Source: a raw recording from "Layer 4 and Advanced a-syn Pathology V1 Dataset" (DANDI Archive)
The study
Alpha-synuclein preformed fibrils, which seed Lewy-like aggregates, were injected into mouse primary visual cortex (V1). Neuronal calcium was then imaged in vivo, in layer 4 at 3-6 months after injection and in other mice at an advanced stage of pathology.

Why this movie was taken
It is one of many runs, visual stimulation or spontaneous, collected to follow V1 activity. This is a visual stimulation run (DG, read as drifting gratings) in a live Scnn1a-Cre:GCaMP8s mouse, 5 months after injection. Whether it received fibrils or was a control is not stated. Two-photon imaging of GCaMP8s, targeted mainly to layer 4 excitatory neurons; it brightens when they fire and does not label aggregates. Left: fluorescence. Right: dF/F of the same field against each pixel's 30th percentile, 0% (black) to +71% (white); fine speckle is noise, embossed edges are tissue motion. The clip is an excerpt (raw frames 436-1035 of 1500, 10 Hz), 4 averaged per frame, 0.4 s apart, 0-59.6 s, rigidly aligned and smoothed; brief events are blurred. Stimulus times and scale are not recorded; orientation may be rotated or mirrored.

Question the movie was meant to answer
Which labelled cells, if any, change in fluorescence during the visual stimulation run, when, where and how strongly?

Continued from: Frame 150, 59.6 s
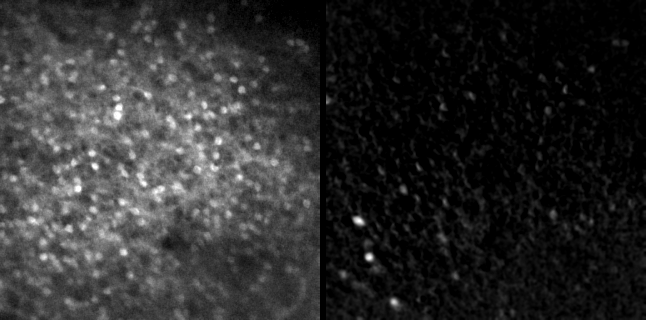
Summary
Layer 4 neurons receive thalamic visual input, amplify it through recurrent excitation and are kept sparse by inhibition. GCaMP8s reports the calcium that enters when they spike. Throughout this excerpt a small, changing minority fires strongly, roughly 25-30 of about 350 visible somata, while most stay near baseline. Two cells at the sparsely labelled margin are active at 0.0 s; both fire again later. Scattered neurons burst at different times until about 17 s, and the field is nearly silent at 17.6-18.8 s. From 22.4 s activity appears increasingly in the lower dense tissue: two neurons fire in offset bursts to 26.8 s, at least ten cells surge together at 34.0 s, and some keep firing for many seconds. A central and a distant neuron fire again at 45.2-45.6 s. A small neuron raised from the start falls silent by about 42 s. After a quiet spell from 49.2 to 54.4 s, two earlier cells rejoin a persistently active one at 58.0-58.4 s. Brief field-wide lifts add about as much light to quiet somata as to the neuropil around them. They probably report shared dendritic and axonal calcium; several (19.6, 34.0, 56.8 and 58.0 s) bring somatic bursts with them, and some accompany movement.

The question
The movie answers this partly. It shows that some labelled cells change clearly, and when and where: marginal cells at 0.0, 9.2, 19.6 and 57.2 s, a close pair in the dense tissue at 28.4 s, a local lower group at 34.0 s, distant and central neurons at 45.2-45.6 s, and three lower neurons to 59.6 s. The strongest reach about +100 to +145% above baseline, beyond the top of the display; many others rise only weakly, and the neuropil lifts reach about 8-19%. Frame averaging, movement and a baseline taken from each pixel's own activity limit exact amplitudes, especially in persistently active cells. A spontaneous run of the same field shows similar sparse bursts and neuropil lifts, so neither is evidence of a grating response. Without stimulus times, the movie cannot show which changes were driven by gratings, nor any tuning or effect of fibrils.

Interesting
First, one lower neuron switches on at 30.4 s and stays raised to 59.6 s. Its signal swings between about +30% and +95%, with repeated climbs, so repeated bursts are likelier than slow calcium clearance. I am fairly sure of the sustained signal but unsure why it occurs: strong input or unusual excitability could do it. Unaveraged traces aligned to stimuli, then cell-attached recording, could separate these.

Second, strong activity becomes concentrated in the lower dense tissue after about 22 s: this region holds about a fifth of the somata but about three quarters of the strong cell activity, much of it from a few persistent cells. The joint onset at 34.0 s could mean shared retinotopic or recurrent input, but uneven labelling or chance could contribute. My confidence is moderate. Test with receptive-field mapping, pairwise correlations and distance-shuffled controls.

Third, two touching somata are very bright in raw fluorescence throughout this movie and in every frame examined from the spontaneous run, yet their dF/F barely exceeds the shared haze. They may hold high indicator or high resting calcium, perhaps with a filled nucleus. I am sure of the mismatch, not its cause. Lifetime imaging with a calcium-sensitive dye, nuclear-exclusion scoring and later phospho-synuclein staining could test it.

